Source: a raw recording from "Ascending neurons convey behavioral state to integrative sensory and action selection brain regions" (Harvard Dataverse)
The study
The authors screen ascending neurons, which project from the fly's ventral nerve cord to the brain, by imaging their axons in the neck connective while the fly behaves on a ball.

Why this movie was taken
It is one of 50 videos, one per driver line; different lines label different neurons and are not controls for each other. Adult female Drosophila, SS25451 split-Gal4 > OpGCaMP6f, tdTomato. Top: side camera, fly facing right on the spherical treadmill, scale unknown. Bottom: synchronized two-photon cross-section of the axons; cyan is OpGCaMP6f (calcium), red is tdTomato (activity-independent), whitish is both. White outlines and magenta numbers are the authors' axon ROI marks and can hide signal. About 0.19 µm/pixel horizontally; vertical scale unknown. 30 frames/s, 0 to 9.97 s, but the two-photon image updates only about 2.3 times/s. No CO2 puff is recorded. This is seconds 102-112 of a compressed 150 s video, picked automatically from fluorescence traces. The panel is noisy and not dF/F, so small changes may be invisible; black margins are probably padding or motion correction.

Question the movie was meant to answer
What does the fly do, and does fluorescence in any marked axon change, when, and in relation to behaviour?

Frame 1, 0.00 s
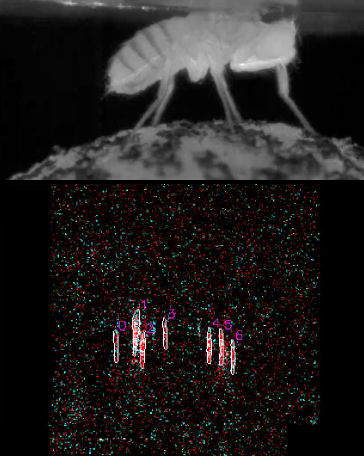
Ascending neurons have their cell bodies and dendrites in the ventral nerve cord, where leg and body motor circuits and their sensory inputs lie, and they send axons through the neck connective to the brain. Other work shows that many of them report behavioural states such as walking, turning or grooming (PMC12222017), which the brain could use to interpret sensation and choose actions. Here the neck cross-section cuts through the SS25451 axons, marked as seven regions in two groups, probably the left and right sides of the connective. When an axon fires, calcium enters through voltage-gated channels and OpGCaMP6f brightens over a fraction of a second, then fades more slowly; tdTomato marks the axon regardless of activity. The recording asks whether any axon's calcium changes with what the fly does spontaneously, since no puff is given.

At this moment the fly appears to be standing, its visible legs extended down to the ball, although one frame cannot exclude a slow step. tdTomato dominates axons 2, 4 and 5, where OpGCaMP6f is present at about half the tdTomato level, while axon 1 already mixes the two markers. Low calcium in 2, 4 and 5 is the likelier reading, but a single ratio also depends on how much of each marker an axon makes. Axons 0, 3 and 6 are weak, and their outlines cover much of them, so their state is uncertain.

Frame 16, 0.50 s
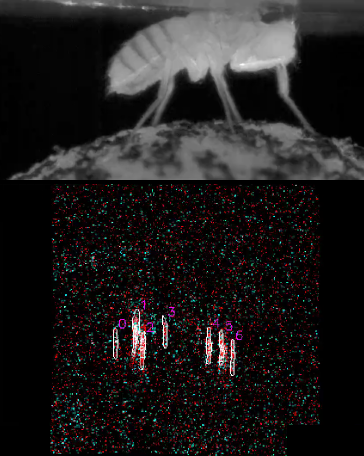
The fly is standing still: over this half second its feet hold the same points on the ball and the ball's pattern does not shift, which rules out the slow step that one frame could not exclude. Standing is not motor silence. In other flies a slow leg motor neuron keeps firing at about 30 spikes a second while the leg is still (PMC7347388), so the nerve cord is probably holding the joints here too, even though the tether carries the body.

Axon 4 gives a first hint of rising calcium. Its OpGCaMP6f is about a quarter brighter than in the opening sample after two more two-photon updates, while its tdTomato is unchanged. That is larger than its usual scatter of about 7%, but rests on very few samples, so it needs to persist to count. Axon 2 is only slightly brighter, and axons 1 and 5 stay within their scatter. The tissue may therefore not offer a true resting baseline: axon 4 could already be on the move when the clip opens.

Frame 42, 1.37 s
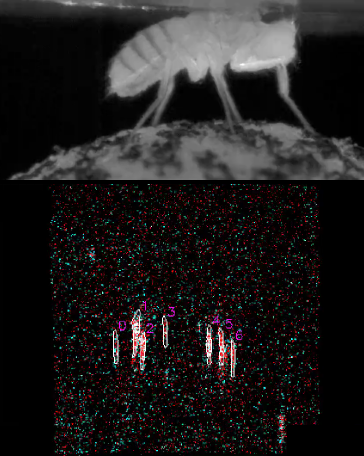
Axon 4 is gaining calcium while the fly stands. Its OpGCaMP6f climbs over both new two-photon updates, to about 1.6 times the opening level by 1.37 s, with its tdTomato almost unchanged. Firing that adds calcium faster than it is cleared would build the signal like this. Axon 2 rises by about a fifth from its opening level, which is suggestive but closer to its scatter. Axons 1 and 5 show no lasting gain, and axons 0, 3 and 6 remain too dim to judge.

The feet stay fixed and the ball does not turn, but the abdomen is sinking: its rear has dropped slowly and smoothly since the start, by just under 1% of the visible body length. The movement runs one way without a rhythm, so a slow change in abdominal muscle tone fits better than pumping. Both changes are under way together, which does not show that either drives the other.

A narrow patch newly visible at the lower edge, far from the axons, carries both markers, so it is more likely labelled tissue shifted into view, or a registration artefact, than a calcium rise.

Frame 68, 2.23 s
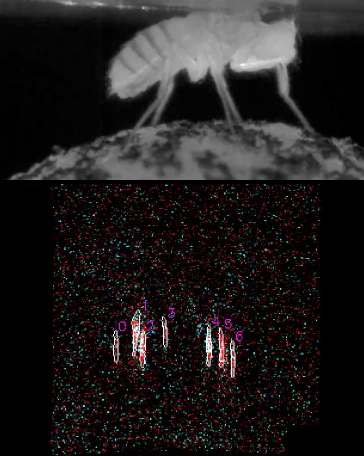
The fly is still standing with all its visible feet planted and the ball essentially still, so its nerve cord is probably holding leg posture rather than generating steps. Its abdomen, however, keeps sinking slowly and has now dropped by about 1% of the visible body length. The thorax does not move with it, so this is bending or lowering of the abdomen itself, probably by a slow change in muscle tone.

Axon 4 keeps its raised calcium. In the one new two-photon sample its OpGCaMP6f is a little below the 1.37 s peak but still about one and a half times its opening level, so most of the gain has persisted. Axon 2 is also slightly above its opening level, while axon 5 stays dominated by tdTomato. Axons could differ like this if they belong to separate neurons with different inputs. Axons 0, 3 and 6 show no clear change.

The two-marker patch at the lower edge is gone in the same sample, which supports tissue shift or registration rather than neuronal activity.

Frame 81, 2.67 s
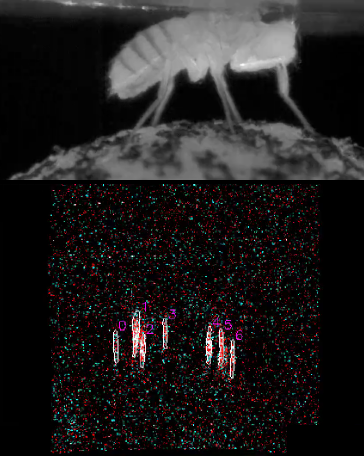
The fly keeps standing on planted feet over an essentially still ball, but its abdomen is still on the way down, now by about 1.4% of the visible body length. Leg circuits are probably just holding posture while abdominal muscles slowly change length.

Axon 4's calcium is holding, not growing, in the one new two-photon sample. Some tdTomato is plain inside it again, and its OpGCaMP6f has dipped slightly, within the usual scatter, yet it remains over 40% brighter than at the start. OpGCaMP6f decays over several hundred milliseconds, so an excess carried across three samples is hard to explain by one brief burst and suggests continued or repeated firing. Axon 2 keeps its small gain. Axons 1 and 5 show no gain, and axons 0, 3 and 6 remain too faint under their outlines to judge.

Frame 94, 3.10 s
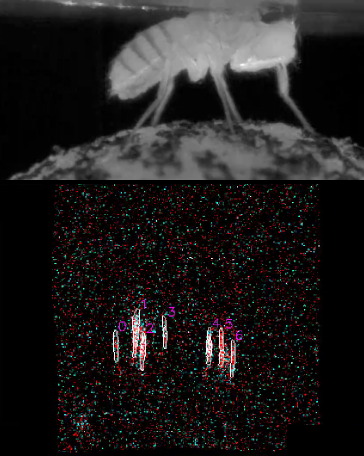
The fly is still standing with its feet fixed, while its abdomen goes on sinking, now by about 1.7% of the visible body length. The slide has been steady for three seconds, too slow and too one-directional for pumping, so a slow change in abdominal muscle tone is the better guess.

Axon 4's calcium is edging up again. In the one new two-photon sample its OpGCaMP6f recovers from the dip to about 1.6 times the opening level, with tdTomato unchanged. Axon 2 is still mixed and little above its start, and axon 5 stays dominated by tdTomato. The coming and going suspected in axon 4 is therefore better read as sample scatter around a rising level than as the signal switching on and off. The outlines shift slightly between samples, but a shift that favoured axon 4 in sample after sample and spared axon 5 would be unusual.

A diffuse patch of both markers toward the lower corner on the side of axon 0 lies away from the patch seen at 1.37 s, and was faintly present from the start, so it is probably standing labelled tissue or background. Axons 0, 3 and 6 remain too faint to judge.

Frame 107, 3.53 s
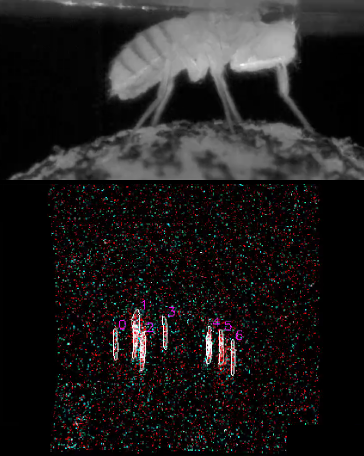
The fly's abdomen has now settled. Its slow descent ends at about 3.2 s, after dropping by nearly 2% of the visible body length, and it holds there. The feet stay fixed, so no step accompanies either the settling or whatever the axons do.

Axon 4 is slightly more active again. In the one new two-photon sample its OpGCaMP6f reaches about 1.7 times its opening level and fills more of the core, while tdTomato changes by only a few percent and still dominates its neighbour, axon 5. Axon 2 joins in more clearly, at about 1.4 times its opening level. Calcium from extra firing could build this way in both, and because they lie in opposite groups they might be counterparts with shared input, though that is a guess. The rise began while the abdomen was moving but has not fallen now that it is still, so abdominal movement alone is unlikely to sustain it; a held abdominal position or an internal state could.

A small focus shift remains possible. Axon 1 shows no clear gain, and axons 0, 3 and 6 remain too faint to judge.

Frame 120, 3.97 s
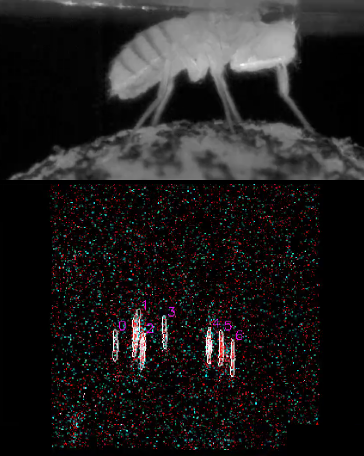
The fly is still standing, its feet fixed on the ball and its abdomen holding the lowered position, so its nerve cord is probably still holding posture. If axon 4 was signalling preparation to move, no step has followed so far.

Axon 4 keeps its raised OpGCaMP6f in the one new two-photon sample, at about 1.7 times its opening level and level with the sample before. Axon 2 also keeps its gain, at about one and a half times its start. Axon 5 remains clearly dominated by tdTomato, which argues against a rise shared by the whole group. Low, steady firing could hold calcium here, whereas a single burst should peak and decay. A high resting ratio of OpGCaMP6f to tdTomato cannot explain it, because axon 4's ratio was much lower at the start; a lasting focus shift still could, though tdTomato has barely changed.

Axon 1 still carries mixed signal with no convincing gain. Axons 0, 3 and 6 remain too faint to judge.

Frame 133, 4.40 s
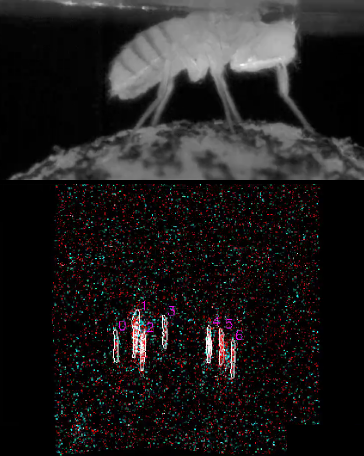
The fly is still standing on planted feet, with its abdomen held low, so the calcium change here comes without an overt action.

Axon 4 continues its slow climb. In the one new two-photon sample, OpGCaMP6f and tdTomato overlap through most of its core, and OpGCaMP6f is about 1.8 times its opening level. The pause in the last note therefore looks like part of a gradual, uneven build-up. Over four seconds this is far slower than OpGCaMP6f itself responds, so the firing rate is probably drifting upward rather than jumping. Axon 2 dips in this sample but stays above its start. Axon 5 stays dominated by tdTomato, so a general rise in the group is unlikely.

Some OpGCaMP6f also appears between axons 5 and 6, outside the tdTomato-rich cores. It could come from fine labelled processes, but misregistration or noise is as likely. Axons 0, 3 and 6 remain unreadable.

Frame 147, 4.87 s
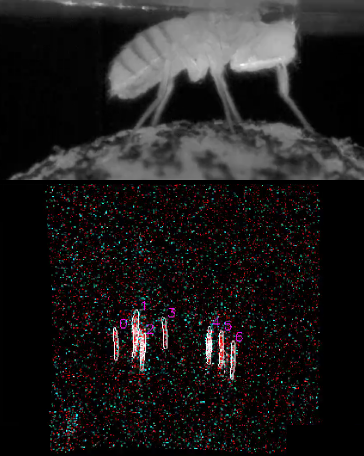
The fly is still standing, with its feet fixed and its abdomen held low, so the change in its ascending neurons still comes without overt movement.

Axon 4 stays high through both new two-photon samples, with OpGCaMP6f at about 1.9 times its opening level. A little more tdTomato shows through in the second, but the difference is only a few percent and within sample scatter, so the neuron has not clearly eased off. Continued firing fits this better than a single bout that is clearing.

Axon 2 has risen too, to about 1.7 times its opening level in the first sample and about one and a half times in the second, while axons 1 and 5 show no such gain. If 2 and 4 are counterparts on opposite sides of the connective, shared input could raise both over the same seconds, but that is a guess. Slow tissue drift could contribute, although it would have to favour one axon in each group and spare that axon's neighbour. Axons 0, 3 and 6 show no readable rise.

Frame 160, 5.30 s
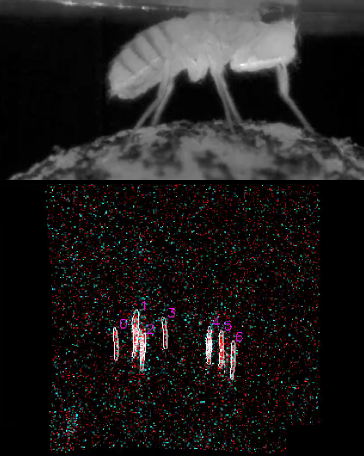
The fly is still standing, with its feet fixed and its abdomen held in the lowered position, so its nerve cord is probably still holding posture. If the rising OpGCaMP6f in axons 4 and 2 reflected preparation to move, no step or other overt action has followed yet.

The ascending neurons give no new calcium reading here. The two-photon image is the same sample as at 4.87 s, down to its background speckle, so the strong overlap in axon 4, the mixed signal in axon 2 and the plain tdTomato in axon 5 are simply held over. This apparent steadiness is not evidence of sustained firing: the neurons could have fired more, or calcium could have begun to clear, without being seen. Whether axon 4 keeps climbing must wait for the next sample.

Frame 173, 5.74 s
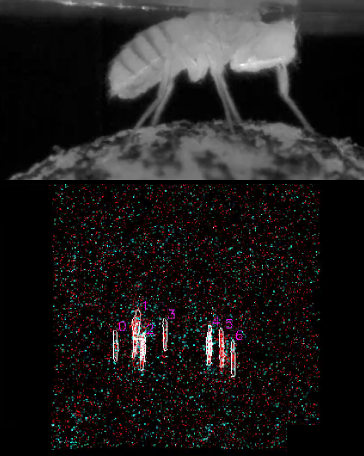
The fly is still standing, its feet fixed and its abdomen unchanged in its lowered position, so the calcium again changes without overt movement.

Axon 4 reaches about twice its opening OpGCaMP6f. In the one new two-photon sample, overlap with tdTomato fills most of its core, extending the slow climb, although the step from the previous sample is small. Axon 2 has climbed to about 1.7 times its start. Both axons now carry much more OpGCaMP6f relative to tdTomato than they did at 0.00 s, while axon 1 and axon 5 do not. That contrast argues against a uniform brightening and makes input reaching 2 and 4 together plausible, without proving it.

Axon 6 shows a tdTomato core without matching OpGCaMP6f, so it shows no rise. The field has shifted slightly, and tdTomato in axon 4 has crept up too, by roughly a tenth, so focus may inflate its change a little. Axons 0 and 3 remain unreadable.

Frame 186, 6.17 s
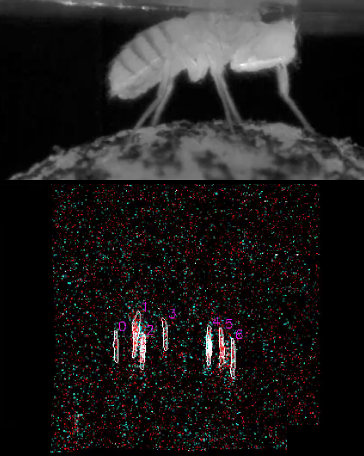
Axon 4 is holding its raised calcium while the fly stands on planted feet with its abdomen held low. In the one new two-photon sample, which appears at 5.77 s, OpGCaMP6f matches tdTomato through nearly all of its core, but its level is the same as in the sample before, about twice the opening level. The slow climb has therefore levelled off rather than jumped. Firing that now replaces calcium about as fast as it is cleared would give such a plateau, although the display is close to its brightest here and could hide a further rise. With no step, grooming or other overt action under way, the input would more likely concern posture, internal state or something the side camera cannot see.

Axon 2 is slightly lower than in the previous sample but within its scatter and still well above its start. Axon 1 and axon 5 show no convincing gain, so the change remains selective. Axon 6 looks more mixed, but its outline has moved. Axons 0 and 3 remain unreadable.

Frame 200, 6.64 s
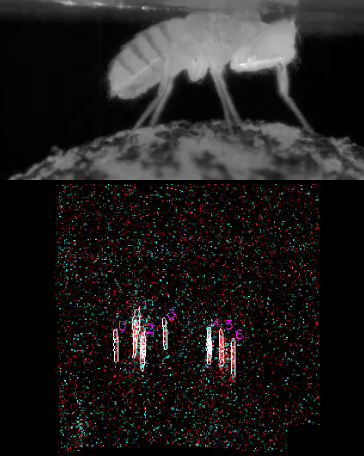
The fly makes a small postural movement. Between about 6.33 and 6.6 s the ball slips rearward under it, by a little under 1% of the visible body length, and the planted feet move back slightly with it, while the thorax stays put. No foot lifts, so this is not a step; a weak push by several legs, or the fly yielding to a small roll of the ball, could cause it. Either way leg proprioceptors probably register the change.

Axon 4 was already at its plateau before this. In the sample that appears at 6.20 s, ahead of the slip, and in the next, at 6.63 s as it ends, OpGCaMP6f stays at about twice its opening level, so the slip neither started the rise nor visibly altered it. A single earlier burst would have faded, so continued or repeated firing fits better. The level also survives another field shift, which makes tissue movement alone less likely.

Axon 2 likewise keeps its gain in both samples. Axons 1 and 5 keep plain tdTomato, arguing against a group-wide rise. Axons 0, 3 and 6 show no readable gain.

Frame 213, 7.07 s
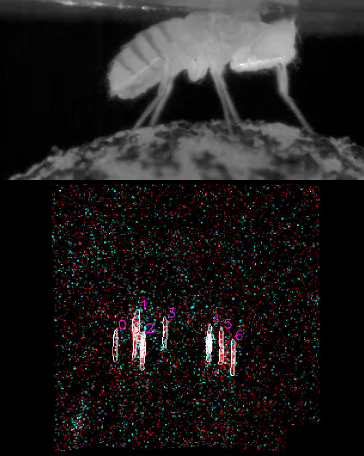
Axon 4 is keeping its calcium high while the fly's small slip on the ball dies away. The ball creeps rearward a trace more until about 6.9 s and then rests, with the feet planted and the abdomen still low. In the one new two-photon sample, OpGCaMP6f matches tdTomato through axon 4's core at about twice its opening level, so the slip has left no visible mark on it. OpGCaMP6f also fringes the core, which may be a small offset between tissue and outline. A lone burst should have faded by now, so continued or repeated firing remains the better guess, driven by something other than stepping.

Axon 2 also keeps its overlap through most of its core, at about 1.7 times its opening level. Its long rise alongside axon 4 favours common input, although the two do not clearly follow each other from sample to sample. Their neighbours do not join them: axon 5 is plainly tdTomato-dominated, especially in its lower half, and axon 1 stays mixed. Axons 3 and 6 show some tdTomato without matching OpGCaMP6f, so neither shows a rise. Axon 0 remains unreadable.

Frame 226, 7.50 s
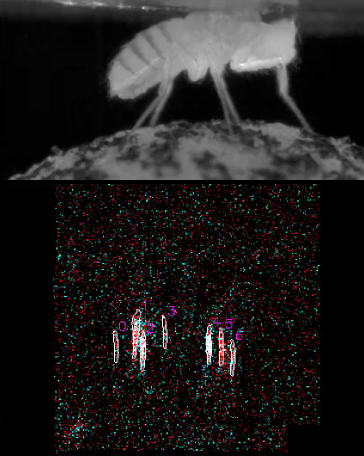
Axon 4 still holds raised calcium, while the fly stands on planted feet over a ball that has come to rest again. In the one new two-photon sample, OpGCaMP6f matches tdTomato through the middle of its core, although a little tdTomato shows near its ends. Its level is the same as at 7.07 s within scatter, so firing has not measurably eased, and the fringe seen then is thinner and was probably not a further rise. Calcium has now stayed level for about two seconds after its slow climb, which needs firing that is continued or often repeated.

Axon 2 has become more mixed, with more tdTomato showing through, but remains well above its opening level. Such swings are within its sample scatter, so they say little for or against shared input with axon 4. Axon 1 stays mixed, with some OpGCaMP6f speckle between it and axon 2, and axon 5 keeps plain tdTomato, so a group-wide rise is still unlikely. Axons 0, 3 and 6 show no readable gain.

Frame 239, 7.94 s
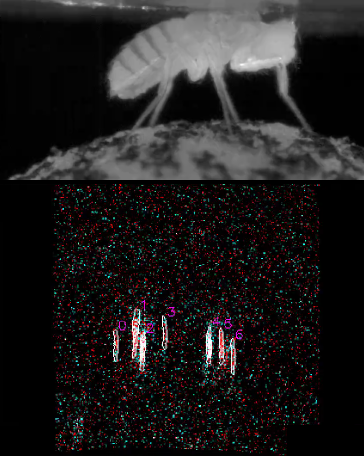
Axon 4 still carries raised calcium while the fly stands on planted feet. The ball creeps rearward once more at about 7.85 s, by roughly 0.2% of the visible body length with the feet still down, a far smaller slip than the earlier one. In the one new two-photon sample, OpGCaMP6f matches tdTomato through most of axon 4's core at slightly over twice its opening level, although a little tdTomato shows in the lower part. No decline has developed. Firing that is continued or repeated would replace calcium about as fast as it is cleared. A focus change that favours this axon cannot be excluded, but its tdTomato has changed far less than its OpGCaMP6f.

Axon 2 is again overlapped through most of its core, at about 1.8 times its opening level, so its long rise alongside axon 4 stands and shared input remains plausible but unproven. Axons 1 and 5 still show plain tdTomato, so the rise remains selective. Faint OpGCaMP6f speckle below axons 4 and 6 could be out-of-focus signal from axon 4 or noise. Axons 0, 3 and 6 show no readable gain.

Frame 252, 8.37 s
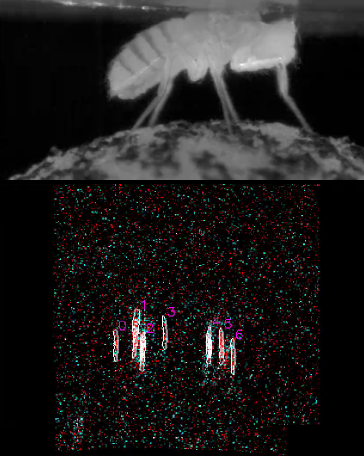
The fly is still standing, its feet planted, its ball almost still and its abdomen held low, so its nerve cord is probably still holding posture. Several seconds after axon 4's slow climb levelled off, no step or grooming has followed. If the rise is real, that long gap makes preparation for an imminent movement a less likely cause than a lasting internal state, a held posture or an input the side camera cannot see.

The ascending neurons give no new calcium reading. The two-photon image is the same sample as at 7.94 s, down to its background speckle, so the strong overlap in axons 4 and 2 and the plain tdTomato in axon 5 are simply held over. Axon 4 may have kept firing or begun to clear its calcium unseen, so its raised signal cannot be counted as lasting beyond that sample.

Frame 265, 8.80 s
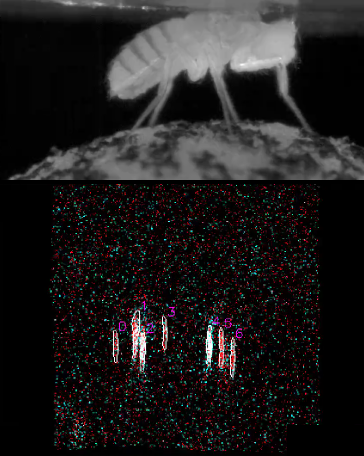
Axon 4 is still holding raised calcium, so the signal that could not be followed at 8.37 s has lasted into a fresh sample. In the one new two-photon sample, OpGCaMP6f matches tdTomato through nearly all of its core, including the lower part that showed more tdTomato at 7.94 s, at about 2.2 times its opening level. That is the highest so far but within scatter of the plateau, and with much of the core near the display's maximum a further rise could be hidden. Calcium from one burst should have largely cleared long ago, so continued or repeated firing fits better.

Axons 5 and 6, in the same group, show plain tdTomato without matching OpGCaMP6f, which argues against a group-wide rise or a general gain in OpGCaMP6f signal. Axon 2 again keeps overlap through most of its core while axon 1 stays mixed, so shared input to 2 and 4 remains plausible. Axons 0 and 3 show no readable gain.

The fly still stands on planted feet with its abdomen low, so axon 4's signal continues without stepping or grooming, which makes a lasting internal state, a held posture or unseen input the likelier guess.

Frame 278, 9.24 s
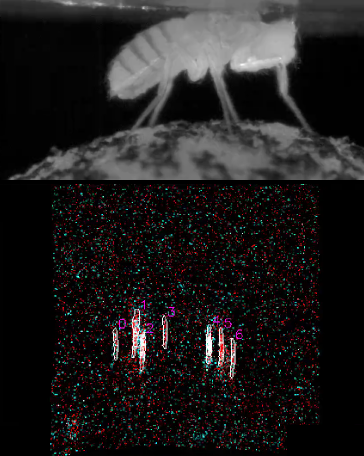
Axon 4 is still carrying raised calcium while the fly stands on planted feet over an almost motionless ball. In the one new two-photon sample, which appears at 8.83 s and is held since, OpGCaMP6f matches tdTomato through nearly all of its core at about twice its opening level, back among the earlier plateau samples after the slightly brighter one. A plateau this long fits continued or repeated firing. A high resting marker ratio is not an alternative, because the ratio was far lower at the start; a slow focus change is, although it would have to spare the neighbouring axon.

Axon 5 again shows plain tdTomato right beside it, so the rise remains selective. Axon 2 keeps overlap in its upper half, but its lower part is more mixed than at 8.80 s, a swing within its scatter. Shared input with axon 4 remains a guess. Axon 1 stays mixed with plain tdTomato. The tdTomato seen inside axon 6 now lies partly between 5 and 6, which reflects a shift of tissue against outline rather than activity. Axons 0 and 3 show no readable gain.

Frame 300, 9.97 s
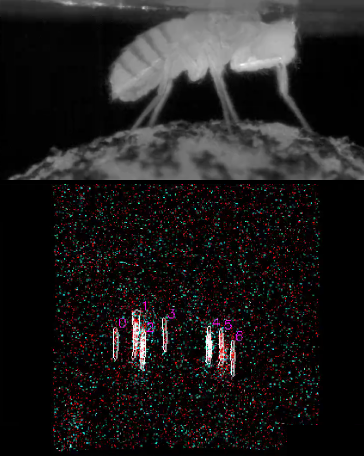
The fly moves its abdomen again as the clip ends. After holding it nearly still for six seconds, it starts lowering it at about 9.43 s and drops it by a further 1% of the visible body length by 9.97 s, roughly two to three times faster than the first descent. The thorax stays fixed, so abdominal muscles are probably changing tone or bending the abdomen. The fly still takes no step and does not groom.

Axon 4 keeps its raised calcium to the end, and in both new two-photon samples OpGCaMP6f matches tdTomato through most of its core at about twice its opening level. The second sample, at 9.70 s, falls early in the abdominal movement and shows no added response, but the display is near its ceiling and no later sample follows, so a response could be missed. OpGCaMP6f speckle just below the axon in the first sample is weaker in the second. The long plateau fits sustained or repeated firing, although a slow focus change cannot be fully excluded.

Axon 2 also stays well above its opening level, so shared input with 4 remains possible. Axon 5 still shows tdTomato with no lasting gain, as does axon 1. Axons 0, 3 and 6 show no readable gain. A lasting internal state, held posture or unseen input remains the likelier guess for the plateau.

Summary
SS25451 ascending neurons carry information from the nerve cord to the brain. Firing admits calcium and brightens OpGCaMP6f, while tdTomato marks the axons regardless of activity. The fly stood throughout, without stepping or grooming. Axon 4 gained calcium gradually, not in a step: its OpGCaMP6f was already climbing in the first second, was about 1.6 times its opening level by 1.37 s, doubled by about 5.3 s, and then stayed level to 9.97 s, while its tdTomato rose by less than a tenth on average. Axon 2, in the other group, rose by about 1.7 times over the same seconds, with more scatter. Axons 1 and 5 did not rise. OpGCaMP6f responds within a fraction of a second, so so slow a climb suggests firing that increased gradually and was then sustained or repeated.

The fly moved slightly three times. Its abdomen sank smoothly from the start until about 3.2 s, by nearly 2% of the visible body length, and held. Between about 6.33 and 6.6 s the ball slipped rearward by a little under 1% of body length, carrying the feet with it. From 9.43 s the abdomen lowered by about 1% more.

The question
The movie answers it largely. The fly stands, lowers its abdomen in two episodes and lets the ball slip once. Axons 4 and 2 gain calcium; the ratio of OpGCaMP6f to tdTomato goes from about 0.6 in the first four samples to 0.97 in axon 4 and 0.86 in axon 2 in the last four. Axons 1 and 5 show no gain, and 0, 3 and 6 show none that can be read. The rise accompanies no step. Its order relative to the ball slip can be resolved: both axons had reached their plateau before the slip, so it did not cause the rise, and their signal did not visibly change after it. The early abdominal lowering does overlap the first part of the rise, but the axons kept climbing for about two seconds after the abdomen stopped. The display clips the brightest pixels, so the size of the rise is approximate and late increases could be hidden. A slow focus change is not fully excluded.

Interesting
First, axons 4 and 2 rise together over several seconds while their neighbours, 5 and 1, do not. They may be left and right counterparts sharing input, and the line probably labels neurons with different inputs. I am confident of the selective rise, less sure it is all firing, and unsure of the pairing, since the two do not clearly follow each other from sample to sample. Ratio traces over the full recording, or volumetric imaging to exclude focus shifts, could test it.

Second, the clip opens with the rise already under way. It could be recovery from something before the clip, such as inhibition during movement that lifts as the fly rests, or a growing internal state. This is a guess. The preceding seconds of the same recording would show which.

Third, the abdomen lowers during the early rise, and again at the end without a visible added response. Abdominal position or tone could feed these neurons, or both could reflect one internal state, or be coincidental. I am confident of the posture changes and unsure of any link. Abdomen tracking over 150 s aligned to unclipped traces, or silencing abdominal motor neurons, could test it.

